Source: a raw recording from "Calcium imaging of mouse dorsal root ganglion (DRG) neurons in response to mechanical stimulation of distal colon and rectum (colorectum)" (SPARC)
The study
The authors record sensory neurons in ganglia still connected to the distal colon and rectum, ex vivo, while the gut is distended, sheared by fluid flow or exposed to chemicals, to characterise colorectal afferents and map where their cell bodies lie.

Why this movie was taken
It is one recording of many, not chosen for what it shows. It films the L2 ganglion of a male mouse, 20.1 weeks, saline group. VGLUT2 sensory neurons express GCaMP6f (brighter when calcium rises); few of a ganglion's neurons serve the colon. The stimulus, read from the file name, is mucosal shear (fluid flow along the colorectal lining); its onset is not recorded. Top: widefield fluorescence, reduced in size. Bottom: same field, aligned, each spot's rise over its baseline relative to its surroundings (black none, white 7%), lightly smoothed in space and time. It hides field-wide changes; focus shifts, movement or debris can light it up, and rings or crescents during shifts are probably dust. 174 frames, 0 to 32.9 s, about 0.19 s apart; one in 19 of 3300 kept, so brief events can be missed. Scale not recorded; the record's pixel size and frame rate do not fit this file.

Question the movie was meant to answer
Does calcium change in any neurons of this ganglion during the recording with mucosal shear, and if so where, when and for how long?

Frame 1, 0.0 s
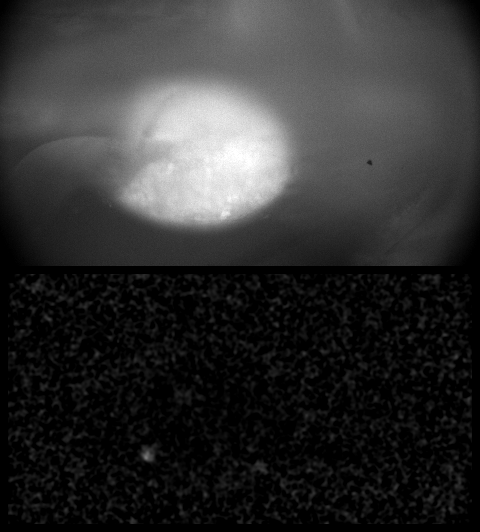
The L2 ganglion is a capsule packed with sensory neuron cell bodies, and it forms the bright oval in the upper image, with a few individual somata resolved along its sharper margin. Each neuron sends one branch to a peripheral target and another to the spinal cord. Only a minority are known to reach the colorectum; most serve skin, muscle and other organs. When flow shears the mucosa, mechanosensitive endings there may depolarise and fire. Spikes that reach the soma open voltage-gated calcium channels, and GCaMP6f in the VGLUT2 neurons brightens over tenths of a second, then dims more slowly as calcium is pumped out or buffered. The recording asks which somata, if any, do this.

Most of the ganglion shows no local rise above baseline now, although its strong resting glow says little about activity, since it combines reporter expression, thickness and out-of-focus light. One compact spot near the tapered end of the ganglion is already elevated, roughly as expected for a single soma. That neuron probably has raised calcium, from ongoing firing or an event before the recording began; shear cannot be credited, because its onset is unknown. A much fainter patch near the opposite lower margin is barely above noise. Whether the spot decays or persists will help separate a transient from a focus artefact.

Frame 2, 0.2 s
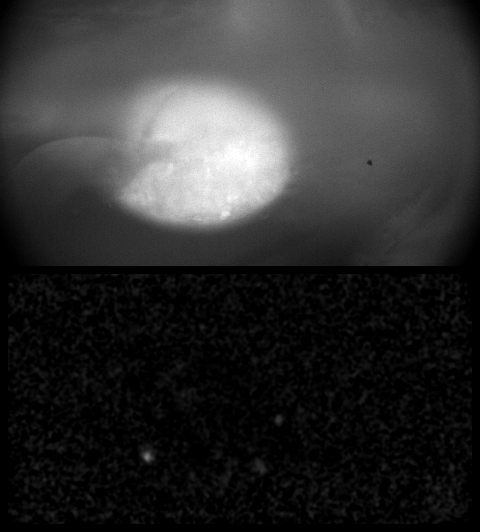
A second neuron may be starting to take up calcium. A small, soma-sized spot has appeared just inside the rounded end of the ganglion, where nothing stood out 0.2 s earlier. A rise this quick fits spikes reaching a cell body and opening its calcium channels, with GCaMP6f following within tenths of a second. The rise is only a few percent at most and seen once, so it remains a candidate until it grows or decays.

The soma near the tapered end keeps its calcium raised at about the same level and position, which argues against a noise flicker. Over so short a time, continued firing and slow clearance after an earlier burst look alike. The faint patch near the lower margin has also stayed in place, so it is less likely to be pure noise than I suggested, though its diffuse shape could mean a deeper, blurred cell or slight focus drift. Nothing yet ties any of these to shear.

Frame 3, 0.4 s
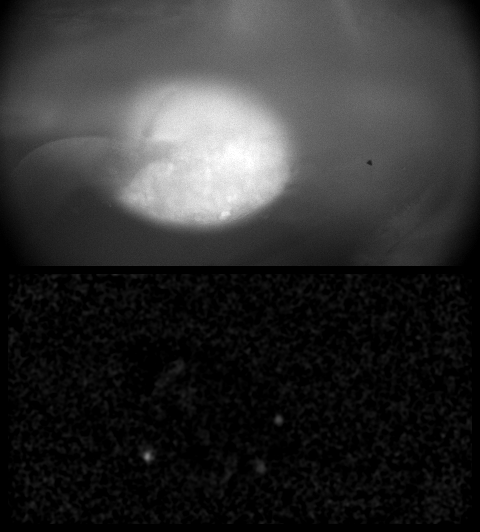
The neuron at the rounded end now looks more like a real calcium responder. Its compact signal has strengthened slightly in the same place instead of vanishing, as expected if calcium entry is outpacing clearance in one soma. The gain is small, and because the map is smoothed in time, neighbouring frames are not fully independent. The soma near the tapered end remains the strongest and has barely changed, so it still shows no clear decay. The patch near the lower margin has become slightly more compact and distinct, which modestly favours a cell body over diffuse drift.

A faint elongated streak has also appeared along the crease in the upper, blurred part of the ganglion. It is longer than a soma and follows a tissue edge, so slight movement or refocusing is more likely than neuronal firing. That shift could also contribute to the weaker spots, so their later time courses matter.

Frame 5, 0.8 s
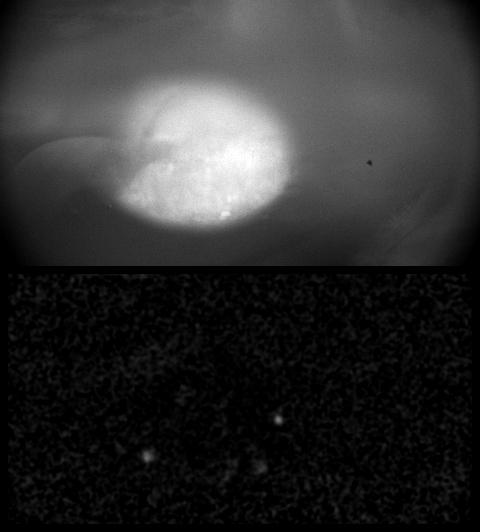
The neuron at the rounded end is still gaining calcium. Its spot has strengthened over each frame from 0.4 to 0.8 s without moving and now roughly matches the soma near the tapered end. A climb lasting more than half a second outlasts what one spike usually produces with GCaMP6f in other neurons, so this cell is probably firing a train whose calcium entry outruns pumping and buffering.

The tapered-end soma has meanwhile slipped slightly, its peak softer and broader. That could be the start of clearance after firing slowed, but the drop is small enough for a little defocus to explain it. One cell rising while the other holds or fades argues against a shared movement driving both.

The patch near the lower margin has broadened slightly but kept its strength and place, so a deeper, blurred cell remains possible. The streak along the crease was nearly gone by 0.6 s, consistent with brief movement.

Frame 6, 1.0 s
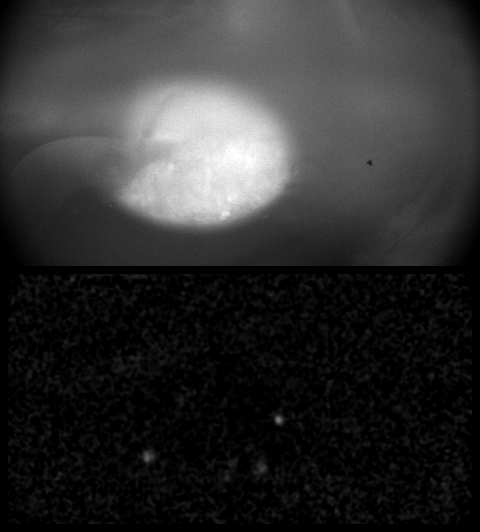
The neuron at the rounded end has stopped climbing noticeably: its spot is about as strong as 0.2 s ago and in the same place. Calcium entry and removal are probably close to balance there, either because firing continues at a steady rate or because the rise has just peaked. A plateau of one frame cannot tell these apart.

The soma near the tapered end is probably starting to clear its calcium. Its signal has slipped in each frame since 0.4 s and is now about a quarter lower, while the rounded-end soma gained strength over the same frames. A shared focus change explains such opposite courses poorly, so slower firing with pumps and buffers catching up is likelier. The patch near the lower margin persists, still diffuse, which leaves a deep, blurred cell and slight defocus both possible. A faint speck beside it barely exceeds the background flicker and does not count as a response. No additional neuron has convincingly joined.

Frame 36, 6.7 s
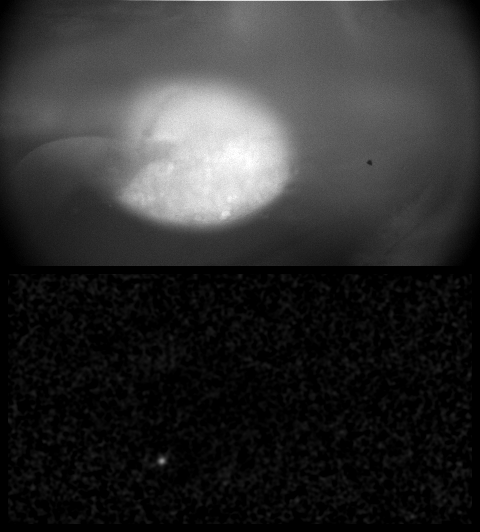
A third neuron has carried the interval's main transient and is now clearing its calcium. Its soma lies beside the tapered-end responder, slightly further into the ganglion; the offset is clear although the tissue has hardly shifted, so this is a different cell. It began to rise at about 1.3 s while its neighbour was still fading, reached a first peak near 2.5 s, dipped, then climbed again from about 4.5 s to a higher peak at 5.9 s. Two unequal peaks fit two bouts of firing, the second stronger or longer, rather than one spike. The signal then fell smoothly in place to about half by 6.7 s, which fits pumping and buffering outpacing calcium entry once firing slows or stops.

The rounded-end soma dimmed soon after 1.0 s and was back at baseline by about 3 s. The original tapered-end soma faded more slowly and was close to baseline by 5.7 s, so both elevations were temporary; the lower-margin patch has largely faded too. One neuron rose as its neighbour fell, which argues against a shared movement, but none can be tied to shear.

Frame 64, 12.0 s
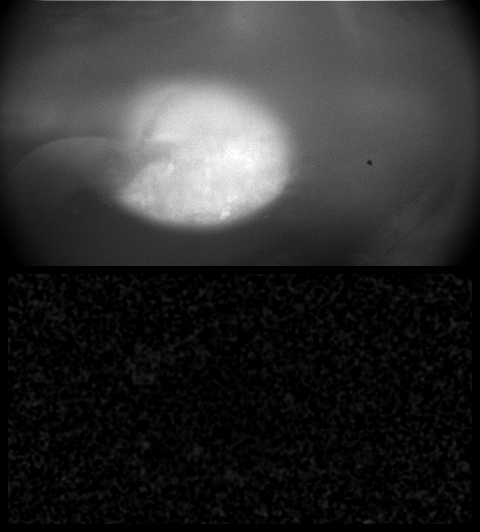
The third neuron has finished clearing its calcium. Its soma, about half bright at 6.7 s, dimmed smoothly and was indistinguishable from its surroundings by about 8.5 s. A full return to baseline supports a transient that pumps and buffers could reverse, rather than lasting calcium overload from damage. From onset near 1.3 s the elevation lasted about seven seconds, including both peaks.

A cell in the middle of the sharper half is probably beginning to take up calcium. A faint, soft-edged patch there crept up after 7 s, has stood above the flicker in most frames since about 10.3 s, and stays in one place. Its rise over seconds is too slow for a single burst and may reflect sparse firing in a deeper, blurred soma; slight defocus remains possible. The lower-margin patch of the opening seconds also brightened weakly for under a second around 11.2 s, too briefly to count firmly.

The texture along the crease changes shape and sign within tenths of a second, most strongly near 9 s, so tissue movement explains it better than firing. No neuron shows a strong response from 8.5 to 12.0 s, but the timing of shear is unknown.

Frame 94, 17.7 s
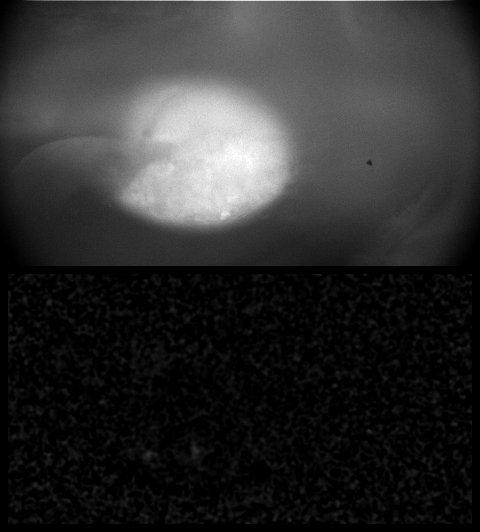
The middle neuron has kept its calcium modestly raised throughout this interval. The patch that barely cleared the flicker at 12.0 s is stronger and more compact by 13.3 s and again at 16.5 s, never falling fully to baseline between. That persistence makes a blurred or deeper soma more likely than when I first noted it, and suggests repeated sparse firing.

The original tapered-end responder has become active again. From about 15.5 s a weak spot sits exactly where that soma was at 0.0 s, clearly apart from its neighbour, and it strengthens slightly by 17.5 s. A cell that fades and then rises once more in the same place has handled its earlier load reversibly.

A third, smaller spot appears lower in the sharper half, toward the rounded end, for about half a second around 16.9 s. It is compact but weak, perhaps a short burst in another soma.

All are far below the third neuron's peak. Their starts are seconds apart, and the crease texture changes form while the spots persist, so movement or one slow focus drift explains them poorly. Nothing links them to shear.

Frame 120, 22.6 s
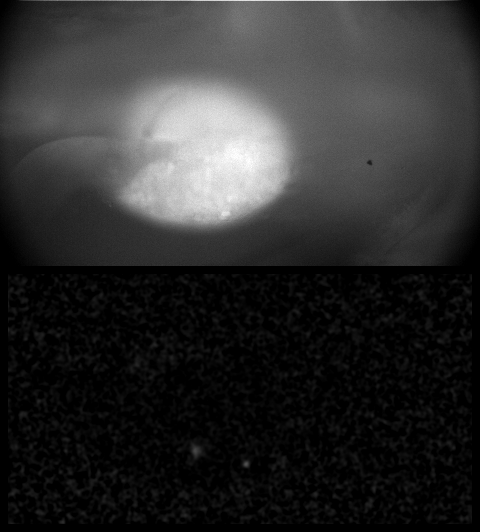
The middle neuron now holds more calcium than at 17.7 s, while the cell lower in the sharper half that showed a brief spot at 16.9 s has become repeatedly active. The middle soma's signal never returned to baseline across the interval, so it has now been raised for about twelve seconds. With gentle rises and dips about a second or more apart, this suggests repeated firing rather than one brief burst. Its soft halo fits a deeper, blurred soma.

The lower cell gives a smaller, sharper spot, probably a soma nearer focus. Calcium rises there at about 19.8, 20.7 and 22.2 s, mostly growing, with partial clearance between, as expected if short bursts of firing arrive faster than pumps and buffers can finish. It has slipped slightly from its last peak by 22.6 s.

The reactivated tapered-end soma peaked near 19.4 s, was close to baseline by 20.9 s, brightened faintly around 21.7 s and is gone by 22.6 s. Its loss while the middle cell stayed raised weakens the shared focus drift I raised earlier. The staggered timing still gives no link to shear.

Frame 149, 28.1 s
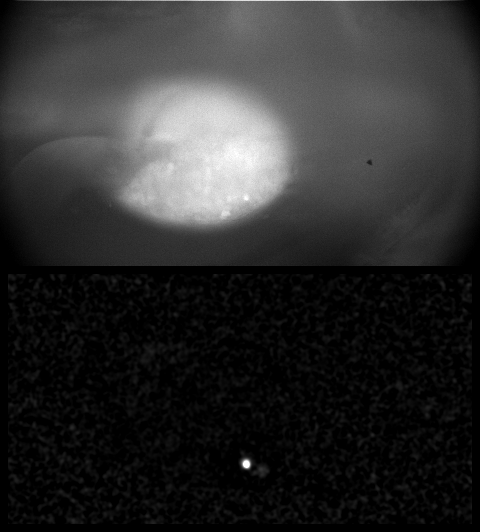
The neuron lower in the sharper half, only slightly active at 22.6 s, has now taken up far more calcium and gives the clearest response so far. After one more small rise near 23.6 s it fell back most of the way by 24.2 s, then climbed steeply to a first peak at 25.9 s, dipped briefly, and reached the top of the display range by about 27 s. Its soma now stands out in the raw fluorescence too, about 12% brighter relative to its surroundings than at rest. A climb over nearly three seconds, with steps, fits firing that accelerates or comes in overlapping bursts, so that calcium entry outruns clearance. From 27.2 to 28.1 s the raw signal is nearly flat, so entry and removal are then close to balance.

A faint, diffuse patch beside it, toward the rounded end, appeared from about 26.2 s. It lies where the lower-margin patch glowed in the opening seconds, when this neuron was silent, so it is probably a separate, deeper source rather than blur from the bright soma.

The middle neuron faded from about 24 s and is back at baseline by 27.5 s, so its rise was reversible. A brief streak along the crease at 27.4 to 27.6 s left the bright soma unchanged, so movement does not explain its signal. Shear remains possible but unproven.

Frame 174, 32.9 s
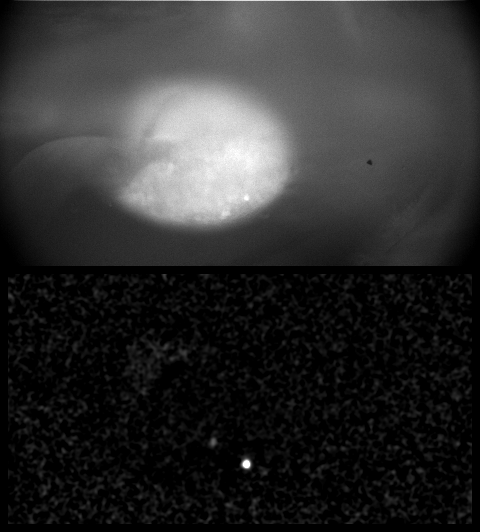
The neuron lower in the sharper half keeps its calcium high to the end of the recording. The map is saturated, but the raw fluorescence of the soma is not: it stays about 13 to 14% above rest from about 29.7 s onward, with only small wavering. Counting from the steep climb that began after 24.2 s, the elevation has lasted more than eight seconds. Continued firing that holds entry and clearance in balance is likelier than one burst, although slow clearance or calcium overload in an injured cell remains possible, since no recovery is seen.

The faint patch beside it has nearly gone while the raw signal of the soma holds, which favours a separate, deeper source over that neuron's own blur.

Another soma in the middle of the sharper half has taken up calcium. It rises weakly at about 31.0 s, then more strongly to a peak near 32.3 s, about as high as the rounded-end neuron reached early on, and dims slightly by the end. It is more compact than the earlier middle neuron and clearly offset from it, so it is a different cell. The diffuse crease texture is probably movement, exaggerated by noise in the last frame.

Several somata were thus active at staggered times, none demonstrably driven by shear.

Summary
Sensory neurons in this L2 ganglion carry spikes from peripheral endings toward the spinal cord. Spikes reaching a soma open calcium channels, GCaMP6f brightens, and pumps and buffers later restore baseline. Activity was sparse and staggered. A soma near the tapered end was already raised at 0.0 s, faded to near baseline by 5.7 s and was weakly active again from about 15.5 to 22 s. One at the rounded end rose from 0.2 to 0.8 s and was back by about 3 s. A neighbour of the first rose from about 1.3 s, peaked at 2.5 and 5.9 s, fell to half by 6.7 s and had recovered by 8.5 s. A middle neuron was raised from about 10.3 s until 27 s.

The strongest neuron, lower in the sharper half, showed weak rises from 16.9 s, climbed steeply after 24.2 s and stayed high from about 27 to 32.9 s. Its raw fluorescence levelled off 13 to 14% above rest; the neighbour of the tapered-end soma reached about 7%, the others about 2 to 4%. A separate soma became active from 31.0 s.

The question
Partly answered. Calcium changed in about six somata out of the many in the ganglion; a diffuse patch near the lower margin may be a seventh. The lower neuron, the tapered-end pair, the rounded-end cell and the late soma are convincing: each is compact, stays in place and also brightens in the raw fluorescence. The middle neuron is likely but blurred.

Whether shear drove any of this is not answered, because its onset is unknown and there is no unstimulated comparison. Three things argue for caution. In a companion recording of the same field, probably during distension, the tapered-end soma was also strongly active and other somata fired at scattered times, so such activity is not peculiar to shear. Tracing in mice finds distal-colon neurons mainly at L6, with fewer at S1 and T13-L1, and lists none at L2 [PMC11263295]. Mucosal afferents are usually silent at rest, answer stroking with brief bursts, and are rare in the splanchnic nerve [PMC6288476]. Long elevations at scattered times fit that pattern poorly. Ongoing activity, or input from other targets, is at least as likely.

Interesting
1. The lower neuron's weak rises came about 1 to 1.5 s apart from 19.8 s and mostly grew before a sustained climb. Its firing may have come in bursts that intensified, through sensitisation, growing stimulus or spontaneous excitability. The pattern is fairly certain, the cause unknown. In this laboratory's preparation GCaMP6f separates single spikes up to about 4 Hz at 100 frames per second [PMC6513768], so full-rate imaging with shear timestamps, repeated shear and spike recording would test it.

2. That neuron never recovered, whereas earlier responders did. Continued firing seems likelier than failing clearance or injury, with moderate confidence, because its earlier small rises reversed and its late signal is a plateau rather than a continuing climb. A longer recording, blocking conduction from the gut nerve, and a viability dye would separate these.

3. Near the tapered end, one soma rose while its neighbour was still fading. Neighbouring sensory neurons can fire together in injured ganglia [PMC12140901], and gap junctions and satellite glia may let one soma influence another [PMC9330736]. Here the link is speculative: in the companion recording the tapered-end soma was strongly active while this neighbour stayed quiet, so any coupling is not obligatory, and chance could explain one pair. Retrograde tracing from the colorectum, repeated trials and gap-junction block would test it.

